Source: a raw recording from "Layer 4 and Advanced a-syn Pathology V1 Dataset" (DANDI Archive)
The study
Alpha-synuclein preformed fibrils, which seed Lewy-like aggregates, were injected into mouse primary visual cortex (V1). Neuronal calcium was then imaged there in vivo, in layer 4 at 3-6 months after injection and, in a different mouse line, at 11-13 months.

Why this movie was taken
It is one of many runs in that collection, made to follow V1 activity; it was not chosen for what it shows. It is a live Scnn1a-Cre:GCaMP8s mouse, 6 months after injection; the file does not say whether it got fibrils or was a control. The run is labelled DG, read as drifting gratings; stimulus times are not stored. Two-photon imaging of GCaMP8s, mainly in layer 4 excitatory neurons: it brightens when they fire and does not label aggregates. Left: fluorescence, fixed contrast. Right: same field, dF/F against each pixel's 30th percentile in this clip, 0% (black) to +160% (white); fine speckle is noise and embossed edges are tissue motion. Raw rate 10 Hz, 4 frames averaged, so 150 frames 0.4 s apart (0-59.6 s), an excerpt of a 1500-frame run. Frames were rigidly aligned and smoothed; bleaching was not corrected. Scale not recorded; the view may be rotated or mirrored.

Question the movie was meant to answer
Which cells in this V1 field change in calcium signal during the run, when, and are the changes shared or separate?

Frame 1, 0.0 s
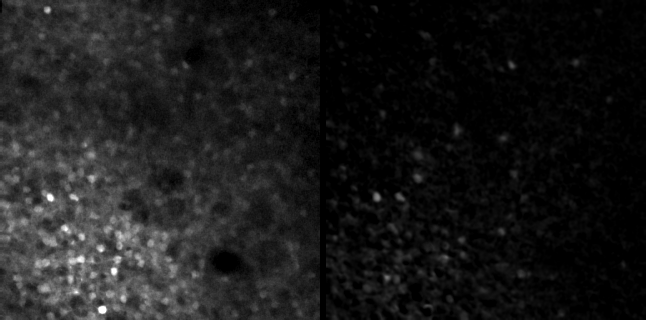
These are mainly layer 4 excitatory neurons of mouse V1, the main cortical recipients of visual input relayed by the thalamus. In other work, a drifting grating drives thalamic and recurrent excitatory synapses onto these cells, while local inhibition keeps the response brief and selective, so only cells tuned to that stimulus fire strongly. Spikes open voltage-gated calcium channels, and GCaMP8s binds the incoming calcium and brightens, fading over a few hundred milliseconds or longer as calcium is pumped out. The run asks which neurons fire, and whether together or separately, in a cortex that may or may not carry seeded alpha-synuclein; aggregates are not visible here.

Small somata crowd one corner of the field and thin out elsewhere, probably because expression or optical access varies, or because the plane cuts layer 4 obliquely. The dark, rounded gaps are probably blood vessels in cross-section, which lack the indicator.

The network is now mostly quiet, with sparse activity. Two neighbouring somata at the edge of the crowded region stand moderately above their baselines, and a few scattered cells rise more weakly. Many cells with bright raw fluorescence show little dF/F, so their brightness mostly reflects indicator level or resting calcium. One frame cannot show whether the raised cells are starting or ending a transient.

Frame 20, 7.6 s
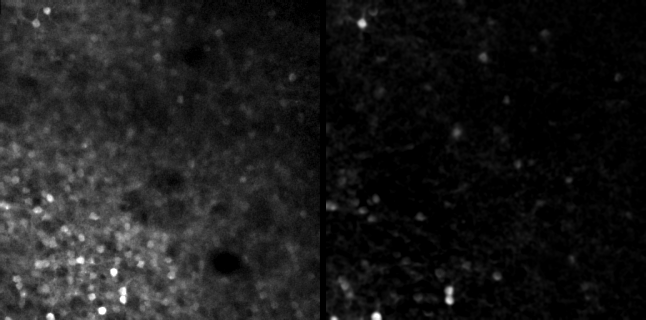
Layer 4 activity stays sparse, and most neurons fire on their own schedules rather than in one network-wide burst. Of the two somata raised at the start, one fades within about 2 s, while its neighbour stays raised past 4 s and then weakens. Deep in the crowded region, two touching somata join in sequence: one is rising by 0.8 s, the other by 2.4 s, and both are still bright now. A cell further along the same field edge lights up by 3.2 s and dips by 6.4 s. At 6.8 s it recovers abruptly, and within the same 0.4 s a soma far away on the opposite side of the field switches on from baseline, so a little of the timing is shared over distance.

Signals held for several seconds outlast a single spike burst, since GCaMP8s loses half its signal in about 0.2 s in mouse brain (PMC10060165), so these cells are probably firing repeatedly. Shared tuning or common input could explain the touching pair, but optical spill between them could also inflate their similarity. Without stimulus times, grating-driven and spontaneous firing cannot be separated.

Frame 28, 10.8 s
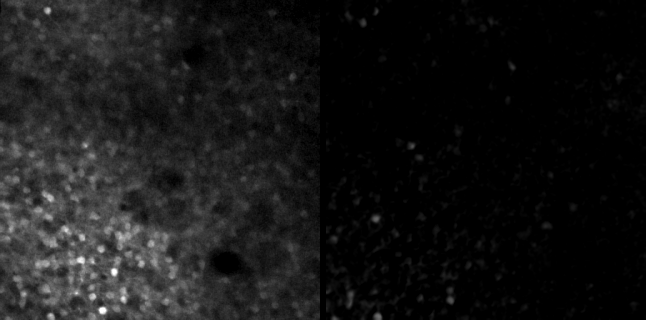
The most active layer 4 neurons are now winding down, and activity moves to weaker, separate signals in other cells. The touching pair is still strong at 8.0 s, clearly weaker by 8.8 s, and faint but detectable at 10.8 s; the cell at the field edge also fades. This gradual loss probably combines tapering firing with calcium clearance and release from GCaMP8s. Several weaker cells fade together between 8.0 and 8.8 s, which could mean a shared drive ended. At 10.0 s the whole field dims by about 8% within 0.4 s, dim and bright tissue alike, and partly recovers at 10.4 s; that step is probably light level rather than silencing, so it should not be counted as part of the wind-down.

Other neurons keep their own schedules. The distant soma that switched on at 6.8 s declines, while a cell beside it brightens by about 9 s and then fades. One soma in the crowded region stays raised throughout, and another near its margin strengthens modestly. The decline is therefore partly shared, but it is not network-wide silencing. The faint mottling across the crowded region at 10.8 s is more likely tissue motion than many cells firing.

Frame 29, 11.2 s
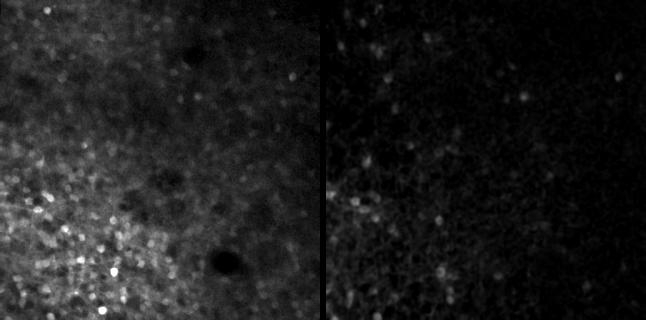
Layer 4 has switched abruptly from winding down to a partly shared activation. Within 0.4 s, a group of neighbouring somata near the field edge, in the upper part of the crowded region, brightens together, and so do separate somata deeper in that region and in the sparse tissue far away. The surrounding neuropil rises too, leaving a faint mesh around quiet somata, so dendrites and axons of many labelled cells probably carry more calcium. Some active somata appear as rings, as expected when GCaMP8s is largely excluded from the nucleus.

Such a fast onset across distant cells suggests a common drive, perhaps thalamic input at a grating onset, or a change in arousal or movement. A focus shift could add to the mesh, but it less easily explains the strong, selective rise of certain somata. Most cells still respond little, and the two somata brightest at 10.8 s remain raised without strengthening, so recruitment is shared but selective.

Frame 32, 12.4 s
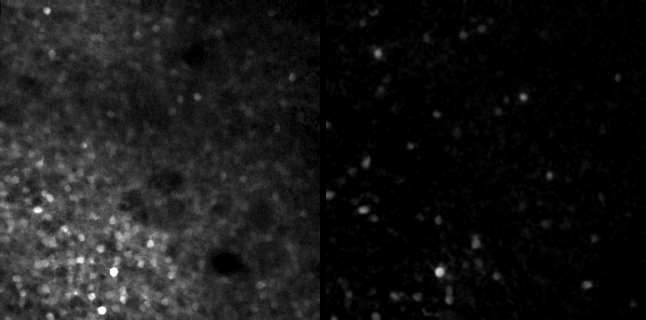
The layer 4 response is narrowing from a broad, brief activation to a few strongly active neurons. The neuropil mesh fades steadily and is nearly gone by 12.4 s, and most of the group near the field edge dims with it. One member of that group instead strengthens by 11.6 s and stays raised. Deep in the crowded region, another soma climbs to a peak near 12.0 s, when short processes, probably proximal dendrites, show beside it, and it is still strong at 12.4 s. Its neighbour toward the sparse tissue rises more slowly through 12.4 s, and a few distant somata are also recruited late.

A shared input that ended quickly, leaving only well-driven or recurrently supported cells firing, could explain this. Local inhibition may help with the narrowing, but it is not labelled.

The deep soma was a ring at 11.2 s and then filled in, so simple nuclear exclusion may not explain it: calcium may be reaching indicator in the nucleus with a lag, or focus may have shifted.

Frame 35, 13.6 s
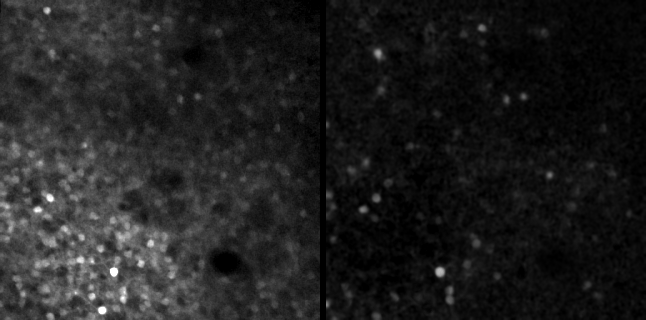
Layer 4 is handing activity from the earlier responders to a few new neurons, while a weaker, diffuse signal builds in the sparse tissue. The deep soma that peaked near 12.0 s stays strong with only slight decline, and one far soma hardly changes, so both probably keep firing. The slow riser beside the deep soma has passed its peak and weakens, as does a late-recruited soma across the sparse tissue.

Near the field edge, a soma beside one of the fading earlier responders brightens by 13.2 s and stands out by 13.6 s. In the sparse tissue, another switches on at 13.6 s beside an already active cell, so even close neighbours start separately.

The haze grows from 13.2 s and is stronger in the sparse tissue than in the crowded region. It may reflect neuropil calcium, perhaps from a new shared input, but added background light would also weigh most on dim tissue, and the large vessel cannot decide between them because it lies below the display floor throughout.

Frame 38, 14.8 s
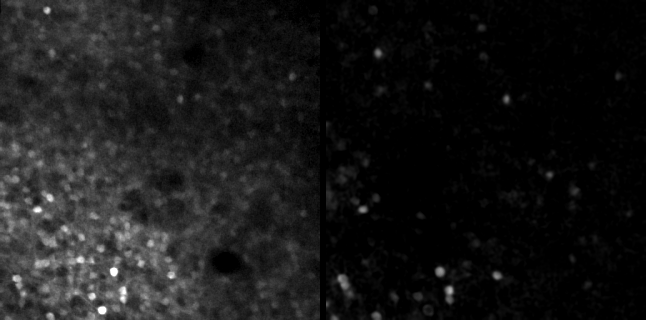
Layer 4 is passing activity to another small set of neurons while the diffuse background signal falls away. At the far edge of the crowded region, two touching somata, barely raised at 13.6 s, climb together and are strong by 14.8 s. A soma at the margin facing the large vessel rises over the same second. In the stacked pair just beyond the deep soma, the same pair that was bright in the first 9 s, one member nearly doubles while its partner holds a steady, moderate signal. These gradual climbs probably reflect repeated firing that adds calcium faster than it is cleared. Similar timing at the far edge could mean shared input, although optical spill could inflate the match there; the stacked pair's unequal change shows spill does not tie it together.

The deep soma holds through 14.0 s and then declines. In the sparse tissue, one of two neighbouring active cells drops by 14.0 s while the other stays bright, again showing separate control.

The haze is nearly gone by 14.8 s. Tissue motion is evident at 14.0 to 14.4 s, so a focus shift is plausible, but a brief neuropil response remains possible.

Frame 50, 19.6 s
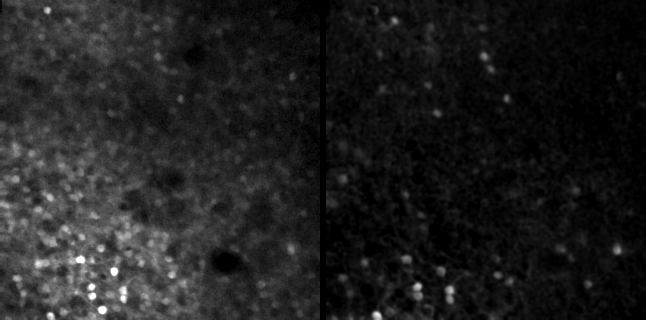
Layer 4 keeps a few neurons active for seconds while others drop out and new ones join. In the stacked pair beyond the deep soma, the stronger member stays bright throughout and its partner gradually climbs, with thin processes, probably proximal dendrites, showing beside it at 18.0 s. The two touching somata at the far edge of the crowded region instead fade from about 16.4 s and are weak by 19.6 s, so cells that climbed over the same second do not share one lasting drive. The deep soma weakens to about 17.6 s and then partly recovers.

Recruitment is staggered. A soma at the lower field edge climbs from about 16.0 s, and one beyond the large vessel from about 17.6 s. In the sparse tissue one soma builds from 17.6 s, and another is nearly silent until it jumps at 18.8 s. In another close pair beside the stacked one, a soma that was already weakly raised steps up at 19.2 s, while its silent partner fires only at 19.6 s and at once outshines it, as expected of a fresh spike burst. A faint mesh also spreads by 19.6 s, perhaps shared neuropil input, but the tissue moved at 18.8 s, so motion could contribute.

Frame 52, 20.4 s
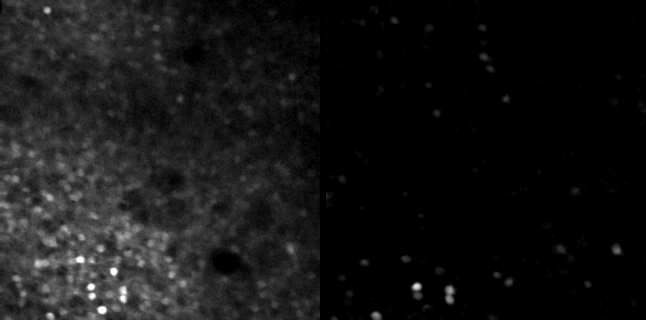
Layer 4 keeps its strongest neurons active while many weaker signals fall, but the sharp loss of background at 20.4 s should not be read as the whole network falling silent. The mesh already thins by 20.0 s. Then the field dims by about 12% within 0.4 s, by nearly the same fraction in crowded and sparse tissue and in dim and bright structures, while the pattern of unchanging cells stays as it was. A drop that uniform is more likely a change in light level than synchronous inhibition or a new focal plane, although falling neuropil calcium may add to it.

Against that falling baseline, the two close pairs remain strongest. In one, a soma brightens further by 20.0 s and stays strong while its touching partner dims, which suggests separate firing rather than optical spill alone. Both members of the other pair stay bright, probably through continued firing. The soma at the crowded margin loses about half its signal, and those beyond the large vessel and at the lower field edge weaken, but how much of this is reduced firing is unclear.

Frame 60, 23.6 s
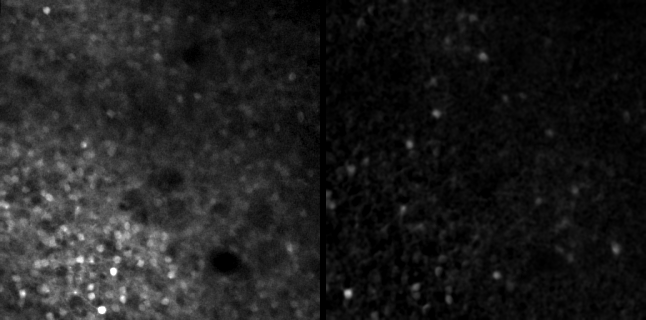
Layer 4 is handing activity from the two close pairs to separate, mostly single neurons, while the tissue begins to drift in depth. The pair whose partner had already dimmed weakens between 20.8 and 21.6 s, while both members of the other pair hold to about 22.0 s and are faint by 23.6 s. This is consistent with bursts ending at different times, followed by calcium clearance.

Recruitment is staggered. At the crowded margin facing the large vessel, one of two neighbouring somata brightens at 22.0 s, peaks near 23.2 s and declines, while its neighbour stays weak. A soma at the upper crowded border joins at 22.4 s, and one near the corner of the crowded region strengthens through 23.6 s, probably by repeated firing. Two sparse-tissue somata also rise by 23.2 s.

The mesh builds from 22.4 s across both regions and may be neuropil calcium. However, the pattern of cells that do not fire also changes between about 22.4 and 23.6 s in all parts of the field, without a matching sideways shift, so the imaged plane is probably moving. Some cells may therefore be leaving or entering focus rather than stopping or starting.

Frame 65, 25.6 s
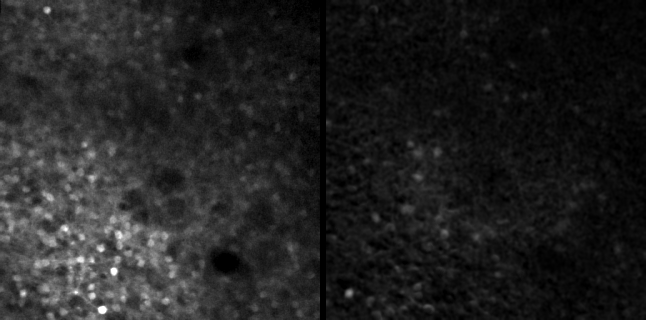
Layer 4 is shifting from scattered single neurons to a weak, locally clustered response along the upper border of the crowded region, while the tissue settles into a slightly different imaged plane. The two sparse-tissue somata that had just risen fade by about 24.8 s, and the soma that joined at the upper border declines gradually. The strong soma near the corner peaks at 24.4 s and then dims, though it remains the brightest, consistent with slowing spikes and calcium clearance.

Inside the crowded region, one soma brightens by 24.4 s and has weakened slightly by 25.6 s. From 25.2 s, several somata beside the fading border cell rise together, along with another deeper in; by 25.6 s one or two more along the margin facing the sparse tissue have joined. A faint haze surrounds this group, so nearby neuropil may share its input, through common thalamic drive or local recurrent connections.

By 24.4 s the pattern of cells that do not fire has changed across the whole field and then holds, so the last traces of the earlier pairs may have left focus. The clustered rise comes after that step, which favours real activity, but the responses are small.

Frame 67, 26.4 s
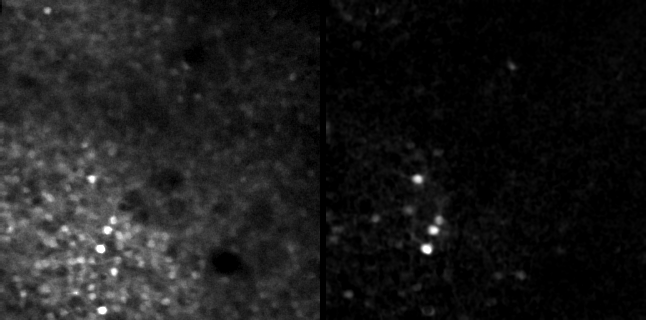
Layer 4 has narrowed from a weak local response to strong firing in three separate neurons on the crowded region's sparse-facing side. One was already slightly raised at 25.6 s, while the two deeper ones were near baseline. All three jump by 26.0 s and strengthen further by 26.4 s, also standing out in raw fluorescence, so fresh spike bursts are likely. A soma touching the middle cell rises more weakly, partly perhaps through optical spill.

This near-synchrony among separated somata fits shared input to similarly tuned cells, or local recurrent excitation. Meanwhile, the other border somata weaken, and the corner soma continues to fade. Lateral inhibition could sharpen this contrast, but it is not labelled.

The haze and motion texture fall together across the field, so the background drop probably owes something to tissue resettling or focus. Far away, one sparse-tissue soma rises modestly from 26.0 s, and two near the large vessel are weakly raised by 26.4 s.

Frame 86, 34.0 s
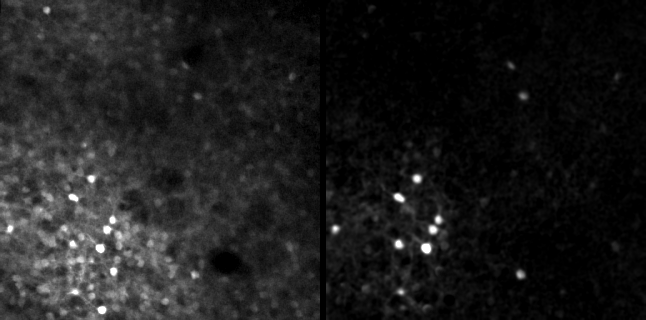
Layer 4 re-engages the three neurons that fired together at 26.4 s in one abrupt shared step and adds new partners. Between the two episodes the deepest of the three stays bright, probably through repeated firing, while the other two dim by 28.8 s and stay moderate to 32.0 s. Some of that dip may be focus or motion, because streaky texture appears at 28.8 and 31.6 s, but a soma at the field edge strengthens to about 30.8 s while they are weak.

At 32.4 s five or more crowded-region somata brighten within 0.4 s: the upper border cell, both members of the middle touching pair, and two that had been faint. A mesh rises with them. At 34.0 s a second step lifts most of them again, and a soma in the sparse tissue and one at the margin facing the large vessel become strong. Such tight grouping, repeated 1.6 s apart, fits shared input or recurrent excitation, though a returning grating cannot be confirmed. The thin processes among these cells are consistent with dendritic and neuropil calcium.

The middle cell's touching partner outshines it from 30.4 to 30.8 s, so optical spill alone does not explain its signal.

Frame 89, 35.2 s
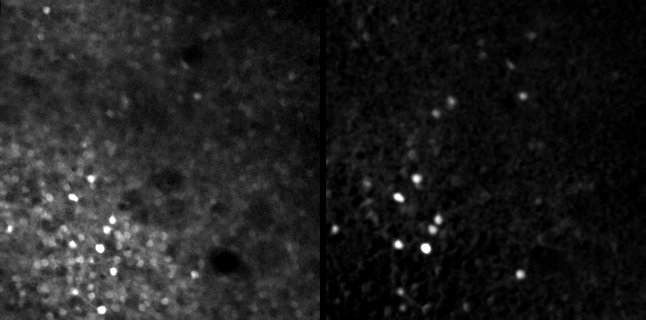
Layer 4 is sustaining the re-engaged group of neurons while their surrounding neuropil quiets. The deepest cell stays saturated on the dF/F scale, so changes in its firing could be hidden. The two other somata that had climbed in the crowded region remain strong, and the upper border cell and the field-edge cell decline modestly. In the middle touching pair, one member dims more than the other, further evidence that their signals are not simply shared spill.

The mesh and the thin processes beside these somata fade gradually. This fits a common synaptic drive tapering while the best-driven cells keep firing, or their calcium clears slowly. Motion texture returns in the crowded region from 34.8 s, however, so focus may also contribute.

Recruitment continues outside the group: in the sparse tissue beyond the upper border, one soma is faint at 34.4 s and clear by 34.8 s, and its neighbour becomes clear only at 35.2 s. Their staggered onsets suggest separate spiking, perhaps on related input.

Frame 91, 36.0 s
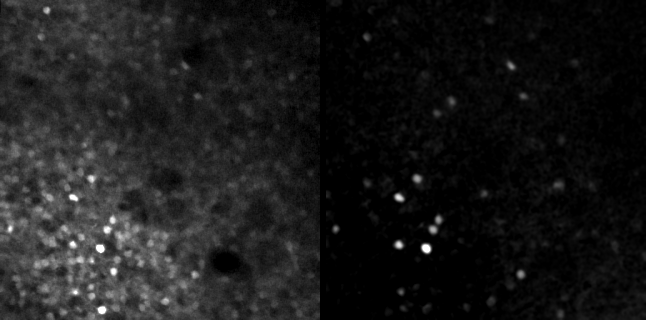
Layer 4 is letting the re-engaged group wind down together, with few new cells taking over. The upper border cell, one member of the close pair, the field-edge cell and the soma at the margin facing the large vessel lose about 40% of their signal by 36.0 s. The middle cell and the two crowded-region somata that had joined the group lose only about a fifth, and the deepest cell remains saturated on the dF/F scale. Such parallel declines fit a shared drive weakening, with spiking tapering and calcium clearing at different rates from differently loaded cells. However, the background also darkens across the crowded region, so focus or tissue resettling may exaggerate the fall.

The two recently recruited somata beyond the upper border are already fading, so their responses were brief. Against this trend, an elongated cell body or process lying along the wall of a small vessel in the sparse tissue brightens by 35.6 s and holds, while its nearby active neighbour dims. A soma in the far sparse tissue also stays modestly raised. These opposite changes could mean separate firing, but movement of the vessel wall could by itself brighten the elongated structure.

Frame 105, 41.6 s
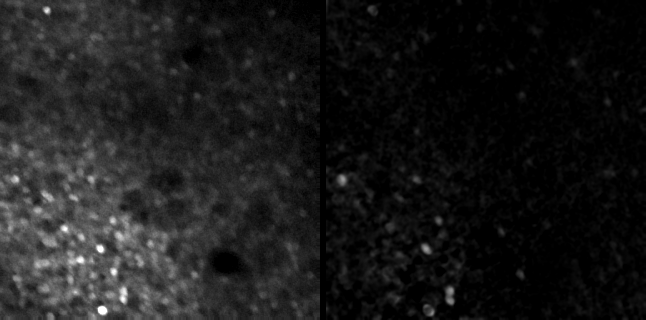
Layer 4 briefly revives the fading group, and then the tissue itself moves, so the later hand-over cannot be read as firing alone. The fall bottoms out near 37.2 to 37.6 s. At 38.0 s the upper border cell, one member of the close pair and the soma facing the large vessel all jump within 0.4 s, and a weak haze returns while the pattern of silent cells is unchanged. This suggests another partly shared input. Recovery is selective: the pair's other member barely responds and then fades, a sparse-tissue soma strengthens through 38.8 s, and a soma beyond the upper border peaks later, near 39.6 s.

Most responders then dim gradually, probably through reduced spiking and calcium clearance, with the deepest cell holding out longest. From 39.2 s, however, the pattern of silent cells drifts across the whole field, and at 41.2 to 41.6 s it briefly resembles that of the first 20 s, as if the earlier depth were back in focus. In just those two frames the deepest cell falls to about half the dF/F ceiling, while the stacked pair near the lower edge, rising from 39.6 s, and a soma near the side edge stand out. A change of plane probably explains much of this exchange, though firing in the newly visible cells may contribute.

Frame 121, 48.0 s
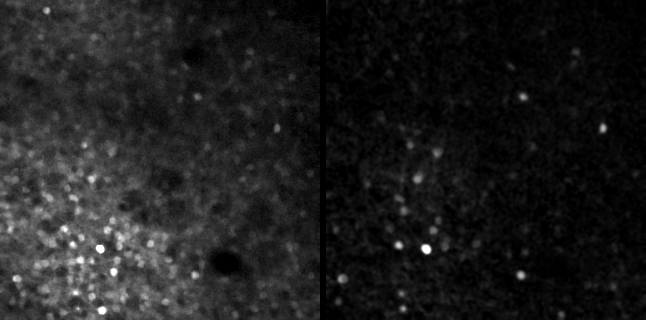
Layer 4 keeps its deepest cell strongly active and draws in a different set of partners once the tissue settles back. By 42.0 to 42.8 s the pattern of silent cells has returned, the deepest cell is back near dF/F saturation and stays there through 48.0 s, and the stacked lower-edge pair and side-edge soma are nearly gone. Such a quick, reversible exchange fits displacement better than a pause in the deepest cell's firing.

The soma facing the large vessel climbs to a peak near 44.4 s and then weakens. Two smaller somata near it and several beside the deepest cell rise between 43.6 and 45.6 s and fade by about 46.8 s, perhaps on weak shared input. In a neighbouring pair inside the crowded region, one member dims while the other rises to match or exceed it by 46.0 s, so they are separately driven. At 46.8 s a soma beside the deepest cell and the middle cell of the earlier group jump together within 0.4 s, which suggests renewed, shared spiking.

By 48.0 s, upper-border somata brighten with a faint mesh, perhaps sharing new input. Far away, one sparse-tissue soma climbs from 46.0 s and another becomes strong only at 48.0 s.

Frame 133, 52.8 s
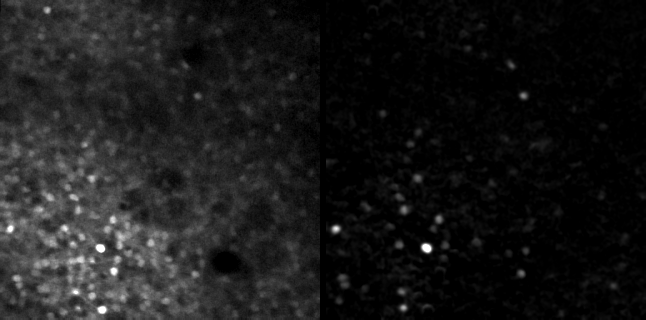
Layer 4 keeps its deepest neuron saturated while partners around it change one by one. The upper-border response proves selective: one soma strengthens by 48.4 to 48.8 s, dips at 49.6 s, is strong again to 50.8 s and then declines, while its neighbours fade by 49.6 s. The soma beside the deepest cell stays strong to 50.4 s, then dims as a soma at the field edge climbs to strong by 51.2 s and holds, probably through repeated firing. In a close pair near the deepest cell, dominance passes from one member to the other by 51.2 s, which optical spill would not produce.

Two somata facing the large vessel brighten again together from 50.4 s and weaken by 52.8 s, perhaps on shared input. In sparse tissue, the elongated cell or process by the small vessel is raised while its neighbour dips, then fades somewhat as that neighbour recovers by 51.6 s, resembling their earlier opposition. Motion texture from 48.8 to 51.2 s makes small changes uncertain, and the haze at 52.0 s is too brief to call shared neuropil activity.

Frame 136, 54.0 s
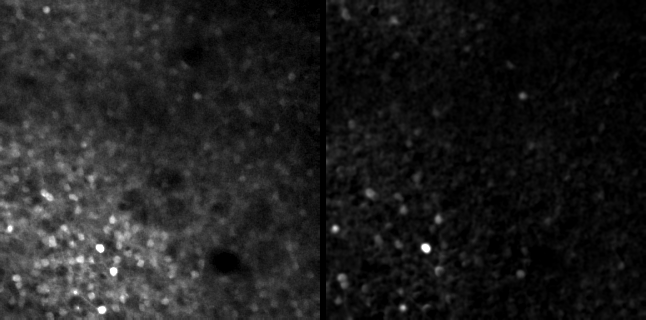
Layer 4 is letting most of its active neurons wind down while one new cell switches on abruptly. The field-edge cell dims stepwise from 52.8 to 54.0 s, as do the upper-border soma and several weaker cells, which fits slowing spikes and calcium clearance. The deepest neuron stays saturated on the dF/F scale. In the sparse tissue, the elongated cell or process and its neighbour now fade together, so their earlier opposition was not a fixed relationship.

Between the field edge and the upper border, a soma that was faint through 53.6 s brightens clearly by 54.0 s in both dF/F and raw fluorescence, so a fresh spike burst is likely. A touching pair near the corner of the crowded region rises modestly.

A mottled haze also builds from 53.6 s, mainly in the crowded region and the sparse tissue beyond it, perhaps from neuropil calcium. However, a crescent around the steadily bright cell at 54.0 s points to tissue motion, so I would not call it a network response yet.

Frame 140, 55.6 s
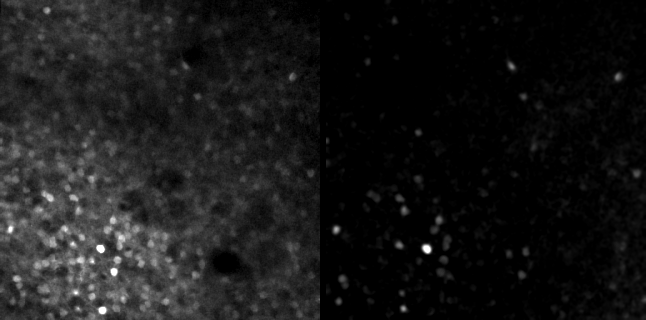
Layer 4 is shifting activity from the crowded region's recent responders to separate cells in the sparse tissue and a few weak neighbours of the deepest neuron, which stays saturated. The soma that switched on at 54.0 s fades steadily and is faint by 55.6 s, so it probably fired only a brief burst; the touching corner pair peaks at 54.4 s and weakens, while the field-edge cell declines by about a fifth.

A far sparse-tissue soma jumps at 54.8 s and holds, a clear fresh response. At 55.2 s several changes coincide: the elongated cell or process by the small vessel brightens, also in raw fluorescence, and somata near the deepest cell and two facing the large vessel rise weakly. Weak shared input could do this, but the pattern of silent cells shifts at the same moment, so a small depth change is an equal candidate, especially for a structure lying on a vessel wall. Its neighbour meanwhile dims, so the two again move in opposite directions.

The field-wide background drop at 55.6 s, about 8% in dim and bright tissue alike, resembles that at 20.4 s, so light level is likelier than network silencing. The earlier haze never became a sustained response.

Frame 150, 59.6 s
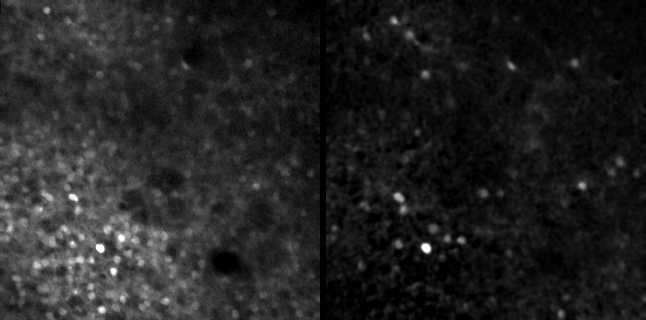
Layer 4 keeps handing activity between small sets of neurons, and the clip ends with a broader rise that cannot be followed further. Several upper-border somata brighten weakly at 56.4 s and fade, while the field-edge cell also declines. Beside the deepest neuron, one soma leads through 57.6 s, its neighbour overtakes it at 58.0 s, and both then weaken, so their firing differs despite a possible shared input. In the neighbouring pair inside the crowded region, the member that had faded returns by 58.0 s and dominates at 59.6 s. A far sparse-tissue soma fades to near baseline by about 57 s as two others switch on from 56.4 s.

At 59.6 s a mesh rises and several separated somata jump within 0.4 s. The selected somata rise far more than the 6 to 10% lift in background and there is no sideways shift to explain it, so a shared recruitment is likely, although a small depth change could add to the mesh and one frame cannot show whether it lasts.

The deepest cell stays at or just below saturation, probably through sustained firing, although impaired calcium clearance is possible and says nothing about synuclein here. Overall, firing was mostly staggered and separate, with brief, partly shared episodes.

